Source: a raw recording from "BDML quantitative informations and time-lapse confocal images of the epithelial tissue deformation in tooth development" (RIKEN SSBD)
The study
The project concerns how the epithelium deforms during mouse molar development. This deposit holds three short, high-magnification recordings of living embryonic molar tooth germ kept ex vivo, inferred to compare cell motility in three regions: dental lamina, enamel knot and growing epithelial apex. Each movie is a different region; none is a replicate or control.

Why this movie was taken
It is the recording inferred to be the dental lamina, the stalk joining the tooth germ to the oral epithelium (internal label 'Stem'). Top, green: YFP fluorescence, inferred to be YFP-actin in a random subset of cells, showing their outlines; dark areas can hold unlabelled cells. Bottom, grey: transmitted light of the same field at the same time. Single confocal plane, 100x oil objective; each panel 42.5 x 17.0 µm, 0.083 µm per pixel. 75 frames, 1.26 s apart, 0 to 94.1 s, each the mean of 4 scans. No stimulus, drug or bleach pulse is recorded. Stage, culture time and orientation are unknown. Drift and photobleaching are uncorrected, so whole-field shifts or dimming need not be biological; the brightest green is saturated. Nobody chose this recording for what it shows, so it may be uneventful.

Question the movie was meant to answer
How much, if at all, do labelled epithelial cells in this region move or change outline over about a minute and a half?

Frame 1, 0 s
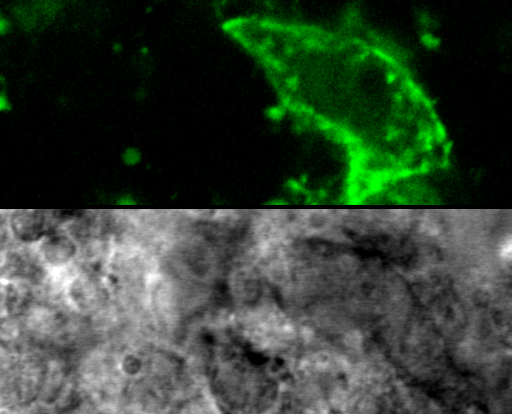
The dental lamina is an epithelial stalk that links the molar germ to the oral epithelium; in the mouse this short connection is also called the dental stalk (PMC4444311). Its cells are held together by cadherin junctions, and beneath each membrane lies an actin cortex whose myosin-driven tension and filament turnover set cell shape. In other cells, small edge movements driven by this cortex take seconds, whereas neighbour exchange usually takes many minutes or longer. This undisturbed recording therefore mainly tests how restless the cell edges are.

At the start, one labelled cell about 22 µm long is stretched and angular, tapering to a point at one end. The inferred YFP-actin is concentrated in its rim and in patches just inside it, as expected of a cortex. The dim, smooth interior is probably nucleus, and the darker spot within it may be a nucleolus. The brightest wedge lies where this cell meets labelled material below, probably two adjoining cortices seen together, though saturation hides its detail. Fine spikes on the convex side and a knob on the opposite side suggest small protrusions, but one plane cannot show whether they are active. Below the concave side lies a small labelled fragment with a short side branch, perhaps the process of another cell. Transmitted light shows tissue filling the dark surroundings, so this cell is not isolated. A separate labelled sphere, a little over 1 µm across, coincides with a round body there, possibly a shed cell fragment. Movement cannot yet be judged.

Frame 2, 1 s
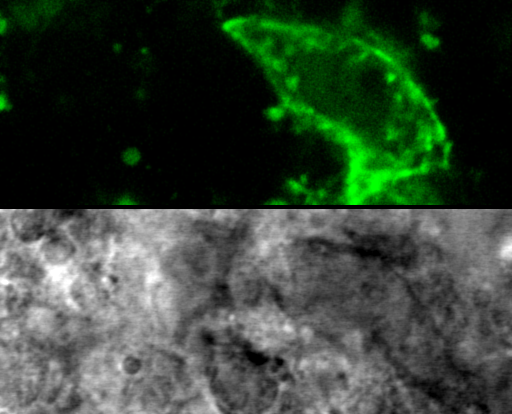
The labelled cell holds its shape over this first 1.26 s: its tapered tip, concave side and junction with the labelled material below stay in place, and the brightness differences along its rim are no larger than flicker. A still outline does not mean an inactive cortex, because actin filaments can turn over and myosin can pull while the forces across a cell edge stay balanced. In other cells, actin-driven protrusions commonly advance about 0.05 to 0.2 µm per second, so one interval would carry an edge little further than this microscope can resolve. Only an abrupt event is excluded here, such as a rapidly swelling bleb; the side knob keeps its size and position.

The separate labelled sphere also stays put. A free body of that size in watery fluid would typically jiggle by nearly a micrometre in this time, so it is probably wedged between cells, attached to one or engulfed.

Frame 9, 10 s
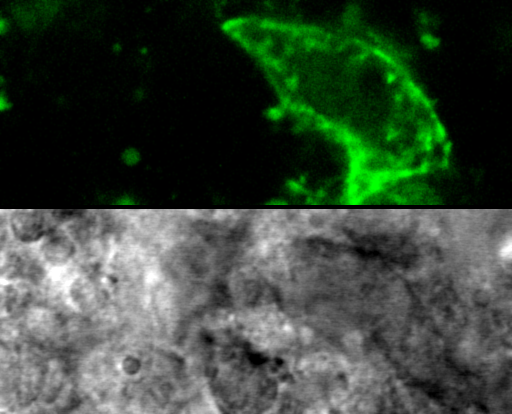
The labelled cell keeps its outline for a further 9 s, so its edges are now quiet by a more demanding test. At the protrusion speeds given earlier, an advancing edge would have moved about 0.5 to 2 µm, yet the tapered tip, concave side and knob have shifted by no more than about 0.1 µm. This argues against fast crawling or contraction in this plane. It does not exclude slower processes: reported filopodial speeds of 0.25 to 1 µm per minute (PMC2992051) would give less than 0.2 µm in this time.

The small branched fragment below the concave side is the one structure that looks less steady. Its side branch is slightly dimmer and perhaps 0.1 µm shorter than at the start, which is too little to call a withdrawal yet.

The side knob neither swells nor withdraws, so it is not a bleb in its fast-growing phase; it may be a stable protrusion or a tethered fragment. The clearest convex-side spike and the inner actin patches also persist. In other cells, cortical actin typically turns over within a few tens of seconds (PMC6080608), so filaments could be replaced without altering this pattern. The sphere remains put, strengthening the case that it is confined.

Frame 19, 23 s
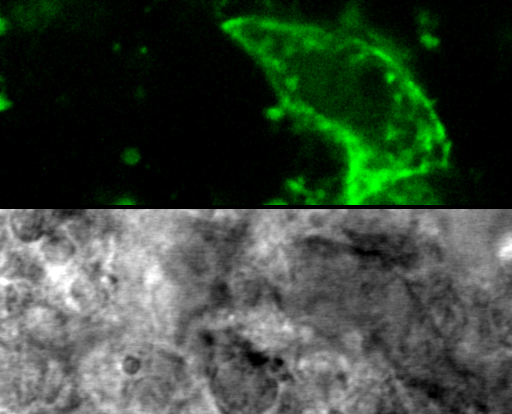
The fragment below the concave side is drawing in, or losing from the plane, its side branch while the large labelled cell beside it holds still. Between 10 and 23 s the branch dims clearly, well beyond the general fading, and its tip comes about 0.2 µm closer to the fragment's body, roughly 1 µm per minute. That is within the range reported for filopodia (PMC2992051), so a small actin-supported process withdrawing is a reasonable reading, though a change of depth could look similar.

The labelled cell's tip, concave side and knob have moved no more than about 0.1 µm in 23 s, so steady edge drift in this plane is below roughly 0.3 µm per minute. That is near or below the slow end of filopodial movement and far below a crawling lamellipodium. The convex-side spike and inner actin patches also persist. Patches that stay put while their filaments probably turn over would need lasting sites of assembly or membrane attachment, though turnover itself is not measured here.

In transmitted light, most unlabelled boundaries stay in place, but one pale margin in the tissue beyond the tapered tip is losing contrast, perhaps a membrane or organelle leaving focus. The labelled sphere remains fixed within a larger pale, rounded outline that resembles an unlabelled cell. This makes engulfment a little more plausible, although overlap in depth could look the same.

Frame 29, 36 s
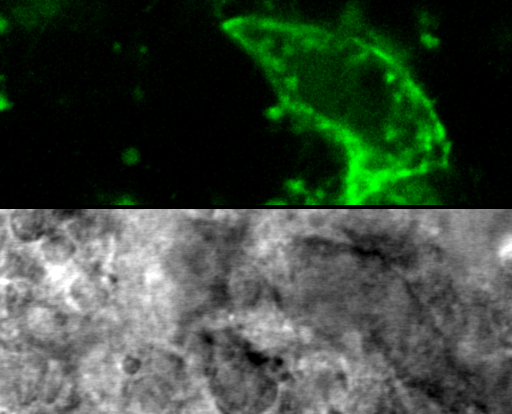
The fragment below the concave side has lost its separate side branch. By about 30 s the branch tip merges with the fragment's body, having come in by roughly 0.45 µm since the start, and by 36 s the fragment is compact. Its body brightens relative to the general fading as the branch shortens, which fits material being drawn into the body better than simple bleaching, although a tilt or depth change of this small piece cannot be ruled out. The fragment probably belongs to another cell, so small actin-rich processes in this tissue can remodel in under a minute.

The large labelled cell does not share in this: its tapered tip, concave side and knob stay within about 0.1 µm of where they began, limiting steady drift in this plane to roughly 0.2 µm per minute, and its spike and inner actin patches hold their places. This doesn't mean the dental lamina has stopped reshaping. Suprabasal cells of cultured molar germs do intercalate (PMC4784948), and movement in cultured incisor epithelium was followed for hours at 5-minute intervals (PMC11192418), so cell rearrangement may be too slow to see here.

Most boundaries and dark granules of unlabelled neighbours stay put too. A balanced, adherent tissue is the likeliest explanation for the quiet cell, but cells weakened by culture could look equally still, and these frames cannot separate the two.

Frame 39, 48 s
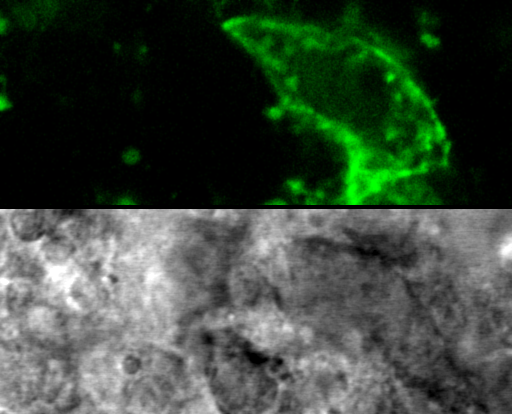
The labelled cell remains quiet at 48 s. Its tapered tip, concave side and knob are within about 0.15 µm of their starting positions, which limits steady edge drift in this plane to roughly 0.2 µm per minute. The inner actin patches and neighbouring granules also keep their places, with no sign of contraction. The dark spot in the probable nucleus keeps its contrast, and the small sphere is brightest in its middle, as expected of an evenly filled body rather than a hollow actin shell.

The branched fragment below the concave side stays compact, so its side branch has not regrown. At the field's edge, another labelled fragment is slowly brightening although the rest of the signal fades. A dim spot just above it, present since the start, is now clearer and joined to it by a faint loop, possibly a thin process or membrane fold. The gain could mean actin gathering there, but material could equally be entering this plane or the field from outside.

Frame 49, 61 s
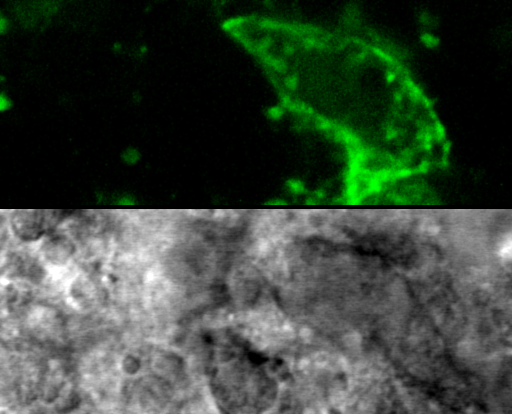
The labelled cell keeps its shape through 61 s, with the tapered tip, concave side and knob within about 0.2 µm of their starting places, so steady edge drift in this plane is below roughly 0.2 µm per minute. The main convex-side spike has lasted the whole minute with steady brightness and reach, whereas exploratory filopodia in other cells often extend and retract within that time. It is therefore probably an anchored process or a retraction fibre, perhaps attached to a neighbour.

The labelled fragment at the field's edge goes on gaining signal while the rest of the field fades, so bleaching cannot explain it. The dim spot above it persists, but the thread joining the two has weakened. The fragment could be accumulating actin or sliding into view. Below the concave side, the other fragment stays compact. Neighbouring unlabelled cells largely keep their boundaries.

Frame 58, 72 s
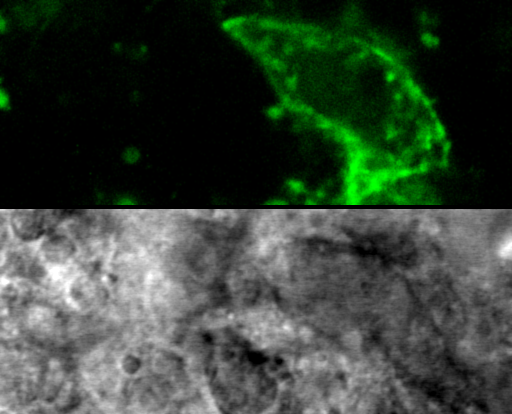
The labelled fragment at the field's edge is changing shape while the large labelled cell stays still. Between 61 and 72 s its body extends upward by about 0.4 µm, its side prong shortens by roughly 0.2 µm, and the dim spot above it fades. Its signal keeps rising against the general fading. A small process drawing its material into a thicker body would look like this, and so would a piece of another cell shifting through the plane or in from beyond the field. Its cut-off view cannot separate these.

The large cell shows no such change. Its tapered tip, concave side and knob remain within about 0.2 µm of their starting positions, so steady edge drift in this plane is below about 0.2 µm per minute. The main spike, the inner actin patches and the dark spot in the probable nucleus keep their contrast, so there is no evidence that this cell has left focus. Nothing suggests a contraction pulse, although a slow pulse lasting a minute or more could be only partly sampled.

The small sphere also stays within its larger pale outline, still consistent with confinement or engulfment.

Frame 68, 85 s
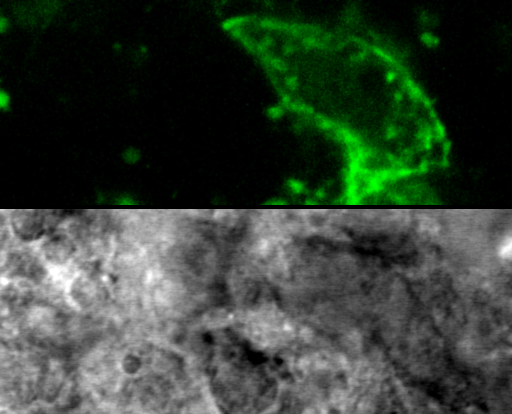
The labelled cell stays still through 85 s. Its tapered tip, concave side and knob remain within about 0.2 µm of where they started, so steady edge drift in this plane is now below roughly 0.15 µm per minute. The main spike and the inner actin patches also keep their places. Any myosin tension in this cortex is probably being resisted by neighbours and junctions rather than shortening an edge, though tension itself is not measured here and a slack cell would look the same.

The labelled fragment at the field's edge keeps the taller, rounder form it had taken on by 72 s and goes on brightening, so its change was not a passing flicker. Whether it reflects actin gathering or a piece moving into view remains open.

Among the unlabelled neighbours beyond the tapered tip, a very dim labelled spot is disappearing much faster than the general fading. A small body drifting out of the plane is the simplest cause. Larger granules and rounded boundaries do not travel, and there is no sign of cell rearrangement.

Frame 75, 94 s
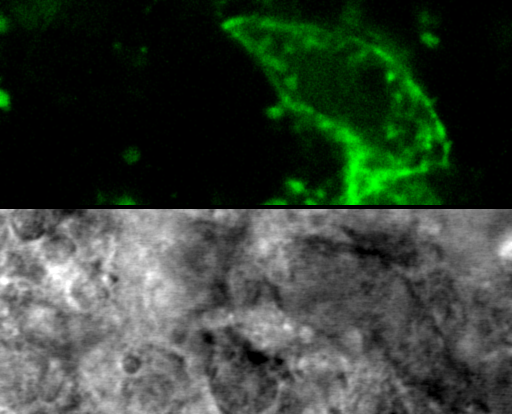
The labelled cell ends the recording with essentially the outline it had at the start. Its tapered tip, concave side and knob are within about 0.2 µm of their first positions after 94 s, and most edge points are closer than that, so steady edge drift in this plane is at most about 0.13 µm per minute. The main convex-side spike and inner actin patches also persist, and the sphere is still held in place. Larger granules and rounded boundaries among the unlabelled neighbours have not travelled, though the dim labelled spot near them is almost gone.

The fragment below the concave side is still compact, and the one at the field's edge remains tall, rounded and brighter than at the start despite general fading. Small actin-rich pieces beside this cell have therefore altered lastingly while its own cortex has not.

For this part of the presumed dental lamina, the answer is no resolvable crawling, blebbing or neighbour exchange over a minute and a half, with remodelling limited to small fragments. Cortical tension resisted by junctions is a likely reason for the stillness, but a slack or culture-weakened cell would look equally still. Slow reshaping of the stalk would need a recording of tens of minutes to hours to detect.

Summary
The presumed dental lamina links the molar germ to the oral epithelium. Its cells are expected to keep their shape because a myosin-pulled actin cortex works against junctions with neighbours. One labelled cell, about 22 µm long, carried inferred YFP-actin in its rim and inner patches. From 0 to 94 s its tapered tip, concave side and knob stayed within about 0.2 µm of their starting places, and the main convex-side spike and inner patches persisted. Most unlabelled neighbours kept their boundaries, and a labelled sphere stayed put. Two small labelled fragments changed lastingly. The one below the concave side lost its side branch over roughly the first 35 s and stayed compact. The one at the field's edge brightened while everything else faded, and became taller and rounder between about 61 and 72 s. Balanced forces would explain the quiet cell, but so would slack or culture-weakened cells, and turnover of actin filaments was not measured.

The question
The labelled cell made no resolvable movement and kept its outline: any steady edge drift in this plane was at most about 0.13 µm per minute. The same tip, concavity and knob are present at 0, 10, 48, 72 and 94 s. Movement was confined to small actin-rich fragments beside it, by about half a micrometre or less; one branch came in at roughly 1 µm per minute. The movie answers the question clearly for this one cell in this plane, but only partly for the dental lamina. One mostly visible cell cannot represent the region, and slower reshaping or movement outside the plane would be missed.

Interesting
1. The side branch of the fragment below the concave side shortens by about 0.45 µm in 30 s, at a speed reported for filopodia (PMC2992051), while the body brightens relative to the general fading. A neighbour's process withdrawing a small protrusion is a reasonable reading, with moderate confidence, because a local depth change could mimic it. Fast z-stacks with a membrane marker would test it.

2. The fragment at the field's edge ends about 30% brighter although the labelled cell's interior has faded by more than a third. Bleaching cannot cause a gain, so actin gathered there or material moved into view. Its cut-off position leaves this open; a wider field and z-stacks would decide.

3. The labelled sphere stays within a pale, cell-like outline in transmitted light for the whole movie. It may be a cell fragment engulfed by an unlabelled neighbour. Confinement is likely, engulfment only plausible; a second membrane label in three dimensions, with lysosome and apoptosis markers, would tell.

4. The inner actin patches keep their places for 94 s, longer than the few tens of seconds in which cortical actin typically turns over (PMC6080608). They could mark lasting assembly or adhesion sites. Persistence is fairly certain, the cause is not. Photobleaching recovery would measure turnover, E-cadherin staining would test adhesion, and laser cutting of the rim would show whether the cortex is under tension.

